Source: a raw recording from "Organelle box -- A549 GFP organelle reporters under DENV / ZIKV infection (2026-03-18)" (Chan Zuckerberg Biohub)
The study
Live human lung adenocarcinoma A549 cells, each well carrying one GFP-tagged organelle marker, are imaged every 6 h with Dengue virus, with Zika virus or uninfected (two control wells). For this marker there are 9 Zika fields (well D6), 9 Dengue fields (C6) and 18 control fields (A6, B6).

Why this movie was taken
It is one field of the Zika well in a systematic collection, not chosen for any event. Left: GFP-RAB11A, a recycling-endosome marker, as the archive's maximum projection, which may not span the whole cell depth; gamma 0.7, fixed contrast, brightest parts may saturate. Right: label-free phase of the same field, one plane, reconstructed from brightfield. Spinning-disk confocal, 0.353 µm per pixel, each panel about 210 µm wide. Only 4 frames, at 0, 6, 12 and 18 h after the first; filming began a few hours after virus was added (exact delay and dose not given). No channel shows which cells are infected. Cells may move, divide or detach unseen between frames. Bleaching, drift and focus are uncorrected. Fields of one well may overlap and are not independent replicates.

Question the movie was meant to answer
Do the distribution or brightness of RAB11A, or the shape and number of cells, change over 18 h in a Zika-exposed well, and how does this compare with the uninfected and Dengue wells?

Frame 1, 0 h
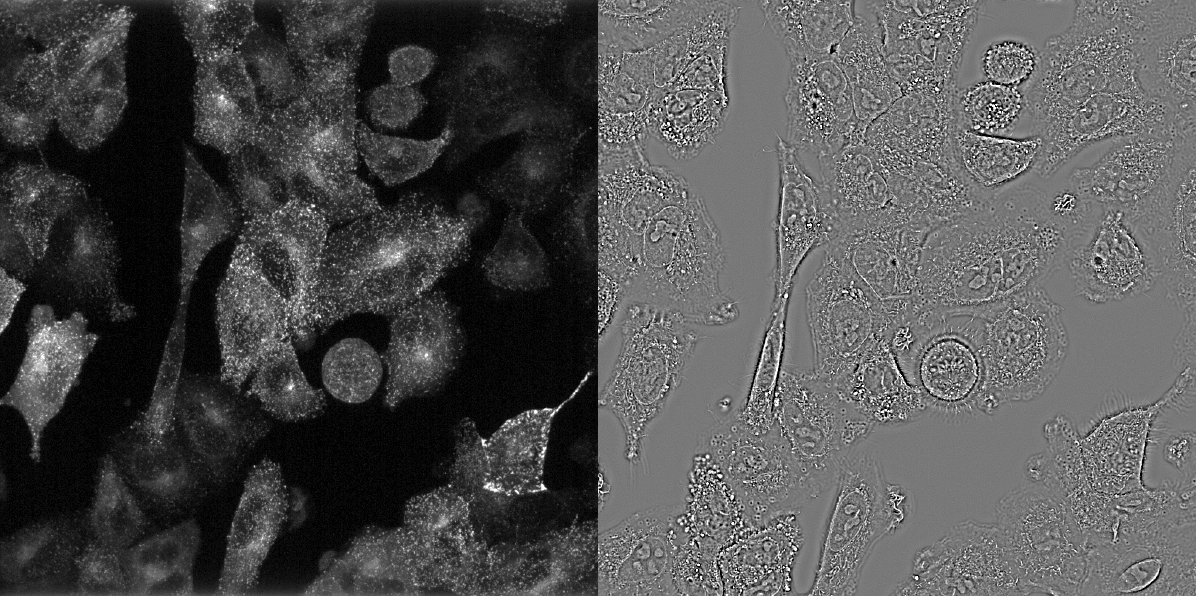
These A549 cells are sorting and returning membrane through recycling endosomes. RAB11A, a small GTPase, sits on these vesicles in its GTP-bound form and recruits motors and tethers. In other cells, dynein gathers the vesicles around the centrosome, while kinesins and myosin V carry cargo such as transferrin receptor back to the surface. Zika enters by endocytosis and replicates on remodelled ER, and new virions leave by secretion, so infection could disturb this traffic directly or through general stress. The experiment asks whether it does over 18 h.

At this first time point the pathway looks ordinary. Most spread cells hold scattered RAB11A puncta, and several also have a brighter cluster beside the nucleus, probably the pericentriolar recycling compartment. Marker level differs greatly between neighbours, probably reflecting unequal expression. One tapered cell instead concentrates signal along its edges and tail, which could mean recycling carriers held at the cortex, or simply thick or folded margins.

The layer is subconfluent, with flat cells, a few stretched thin, and open gaps. A large sphere ringed by fine retraction fibres is probably in mitosis, and two touching round cells may be recent daughters, though detachment or dying is possible. Because virus was added hours earlier, this is not a pre-infection baseline, and nothing here identifies infected cells.

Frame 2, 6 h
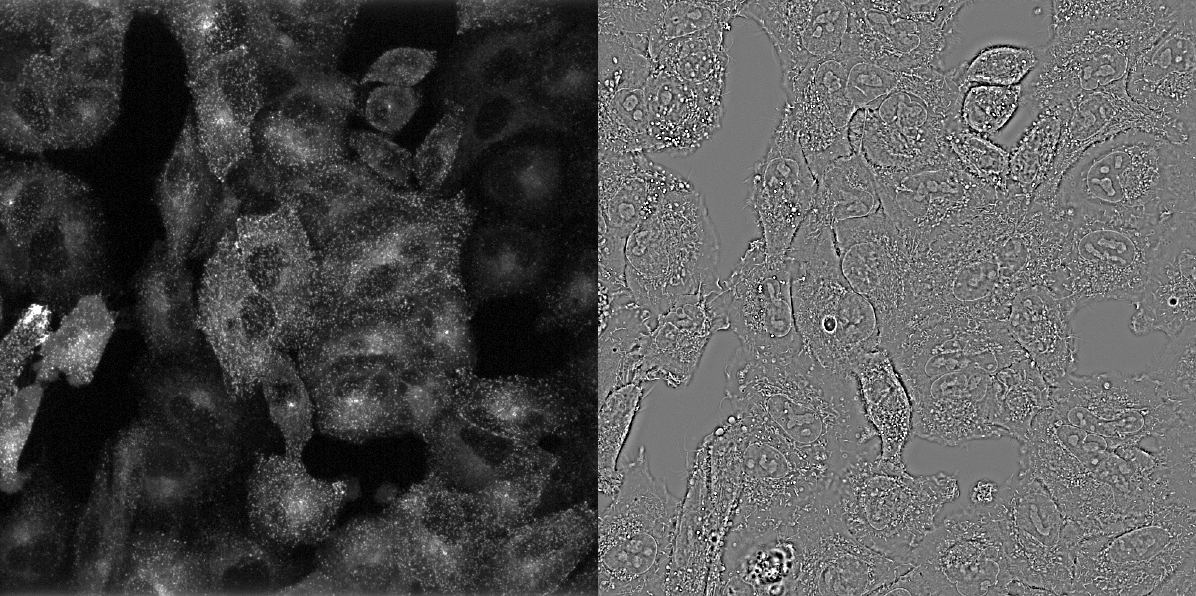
The layer is still growing and spreading, and its RAB11A pathway remains broadly intact. Cells now occupy about nine tenths of the field, up from roughly three quarters, and have closed much of the central gap. The large sphere is gone. In its place lie two oval nuclei pressed side by side, each with its own RAB11A cloud on the side away from the other, as expected if two daughters each rebuilt a recycling compartment. Mitotic exit is therefore the likeliest reading, though division itself was not seen. The round pair has begun to elongate and flatten, favouring daughters or re-attaching cells over dying ones. Just beneath them, two slender cells lie where one angular cell was, perhaps another division.

Most cells keep scattered RAB11A puncta. The small cells on either side of the former sphere keep a tight juxtanuclear focus, while the focus of the elongated central cell has broadened into a band beside the nucleus, so clustering varies cell by cell. The edge-bright cell is no longer recognisable, while a cell at the opposite side now has intense marginal patches, so this state probably arises in individual cells. One compact granular clump may be a dying cell. None of this can yet be assigned to Zika.

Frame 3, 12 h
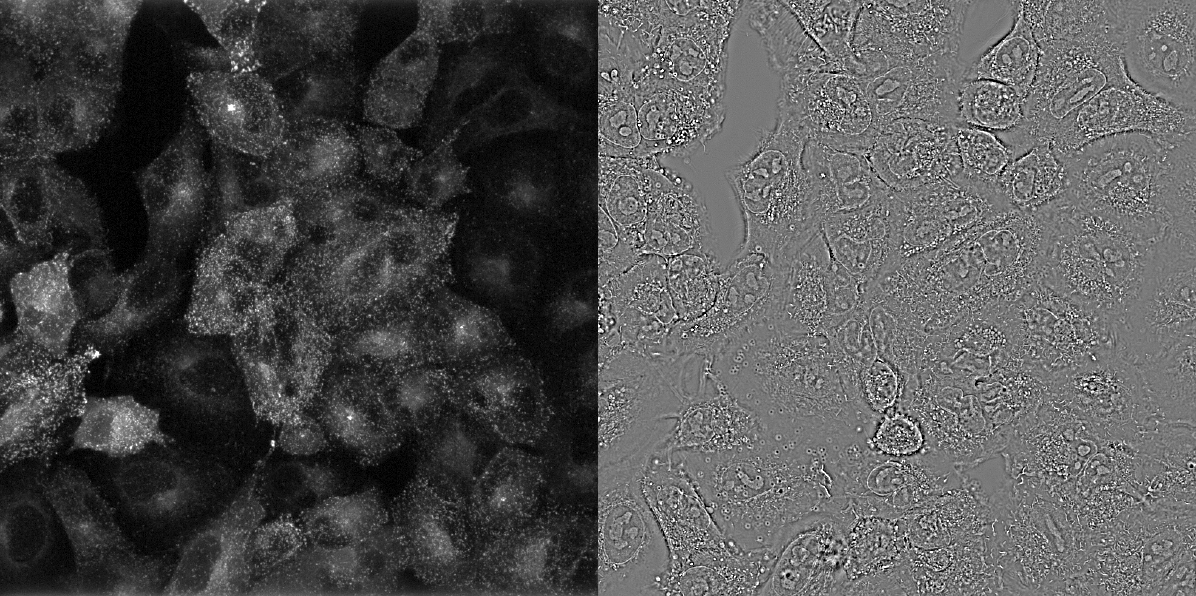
The A549 layer is still closing up by spreading and moving, with no widespread collapse of RAB11A recycling. Cells have covered most of the lower-central and right-hand gaps, leaving mainly the upper-left one open. Several cells keep a juxtanuclear focus among scattered puncta. One upper cell, probably the same one that had a focus there at 0 and 6 h, now has a brighter focus that is no narrower than before. It has also pulled in to a rounder outline. More carriers may have gathered at the centrosome, but a thicker cell could also brighten the focus, and one cell cannot show a viral effect. Just above it, another cell carries unusually coarse RAB11A puncta where it narrows.

The brightly expressing cells at the left edge have rearranged. One now looks well spread and full of puncta, with intense signal mainly at a protruding tip. If it is the edge-bright cell from 6 h, that state is reversible and follows cell shape; carriers at the tip could supply membrane, though thickness could also brighten it.

Below the central cells, a slender neighbour seems to have shortened into a compact cell that still holds a small focus. A beaded thread nearby is probably a retraction tether; a cytokinetic bridge is less certain. Infection status remains unknown.

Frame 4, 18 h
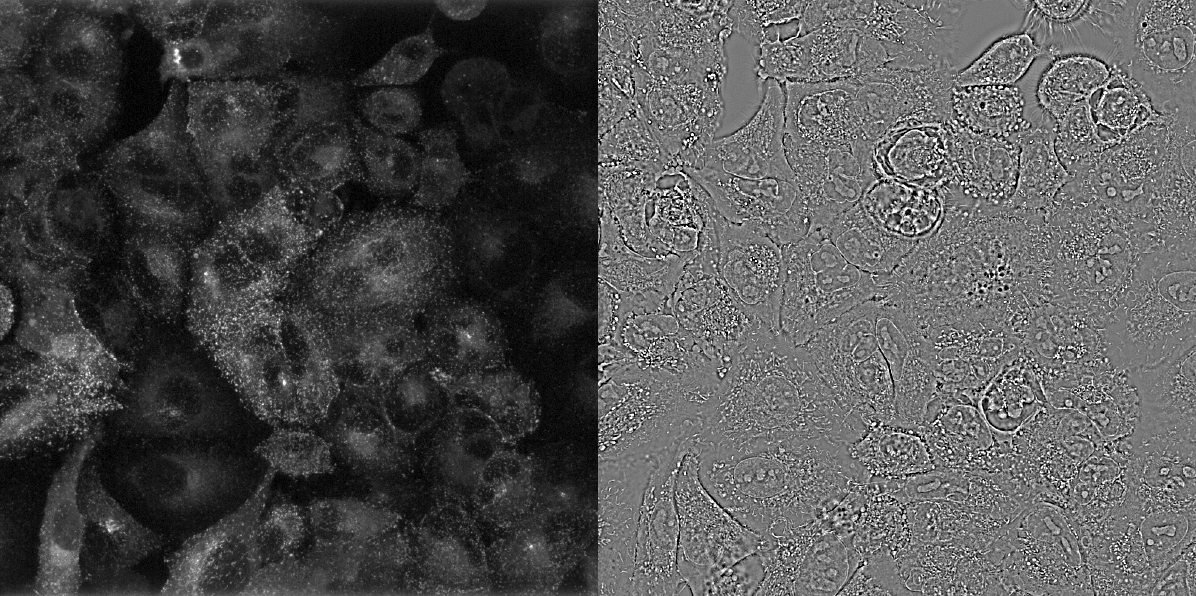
Several A549 cells have now rounded or heaped up within a nearly closed layer. They include a touching pair in the upper centre, two adjoining cells to the upper right, and single cells to the lower right and far left. Unlike the smooth mitotic-looking sphere at 0 h, most look coarse, and at the upper right, lower right and far left a cell body sits inside clear spaces bounded by an outer rim. This could be one cell lodged in another (entosis), a shrunken cell pulling from its neighbours, or large vacuoles. RAB11A is not lost from the pair: the upper cell keeps a broad central patch, and the lower one has bright puncta and thin rims around dark vacuole-like spaces, although a bright neighbour overlaps it. Zika can cause heavy vacuolation in some cells, but in A549 apoptosis is usually reported nearer 48 h [PMC8835863], so stress or crowding remains plausible. A rounded cell at the top edge, held by retraction fibres, is a better mitotic candidate.

Most flat cells keep dispersed RAB11A puncta, and in the bright central group a juxtanuclear focus stands out, so recycling has not collapsed. The upper cell's focus has loosened to a faint patch, which weakens any idea of progressive clustering. The compact cell below the centre has flattened, so its rounding was temporary. RAB11A signal per occupied area is about a fifth lower than at 0 h, mainly because bright areas shrank; bleaching, lower expression or cell replacement could contribute.

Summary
RAB11A marks recycling endosomes, which return internalised membrane and receptors to the cell surface. Motors can gather these vesicles near the centrosome or carry them outward.

At 0 h, the subconfluent A549 cells held scattered RAB11A puncta, several had a juxtanuclear cluster, and expression differed widely between neighbours. One cell concentrated the marker along its margins, and a large sphere on retraction fibres was probably in mitosis. By 6 h two apposed nuclei, each with its own RAB11A cloud, lay where the sphere had been, so it had probably divided. Spreading raised cell cover from about 76% to 89% at 6 h and 96% at 18 h. One upper cell's focus brightened at 12 h and loosened by 18 h, while a cell right of the former sphere seemed to keep a tight focus throughout. At 18 h most cells were flat with dispersed puncta, but several had rounded or heaped up, some with a body inside clear, rimmed spaces. Recycling endosomes kept their broad organisation while the marker dimmed; the frames show where they are, not how fast they traffic.

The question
This movie answers for distribution and shape in one field, and the comparison covers only a few fields. RAB11A showed no field-wide collapse or progressive clustering. Signal per occupied area fell by about 22%, and compact bright foci fell from 83 to 43. A second Zika field fell only about 5%, three uninfected fields changed by −4 to +12%, and one Dengue field rose about 3%. The stronger dimming is therefore not reproduced even within the Zika well. Bleaching alone is an unlikely cause if exposure was equal in all wells; expression, focus and cell replacement remain possible.

Cell shape separated the fields more clearly. Coarse, strongly refractile material covered 4–6% of this field until 12 h and 16% at 18 h. The second Zika field rose from 2% to 14%, the three uninfected fields stood at 1–2% at 18 h, and the Dengue field stayed near 5%. This fits a Zika effect, but one Zika well, one focal plane and differing cell densities cannot separate virus from well effects. Infection status is unknown, there is no pre-infection frame, cell number was not counted, and six-hour gaps hide divisions and losses.

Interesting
1. Rounded cells with clear spaces appear at 18 h, and RAB11A persists in their bodies or rims. They could be dying or vacuolating with Zika, or be cell-in-cell structures; entosis occurs constitutively in some adherent cancer lines and can follow mitosis [PMC5505699]. I am confident of the change, not its cause. Similar rounded and granular cells in the second Zika field, and none with clear spaces noticed in three uninfected fields, make it worth following. Viral-antigen staining, a death dye, a membrane marker, z-stacks and faster imaging would separate these.

2. RAB11A concentrates at edges or tips in a few cells, strongly at 0 and 6 h and at one tip at 12 h. Uninfected fields also contain bright-edged or bright-tipped cells at 0 h, so this need not be viral. Carriers may gather where membrane is added or withdrawn, or the margins may be thick or folded. Confidence is moderate for the pattern, low for the mechanism. Compare a membrane dye in z-stacks and track transferrin recycling.

3. The upper cell had a focus at 0 and 6 h, brightest at 12 h as it rounded, and only a faint patch at 18 h. It may be centrosomal gathering linked to the cell cycle, or a change in cell thickness. Confidence is moderate that it is one cell, low for the cause. Image every few minutes with centrosome and cell-cycle markers, then inhibit dynein.

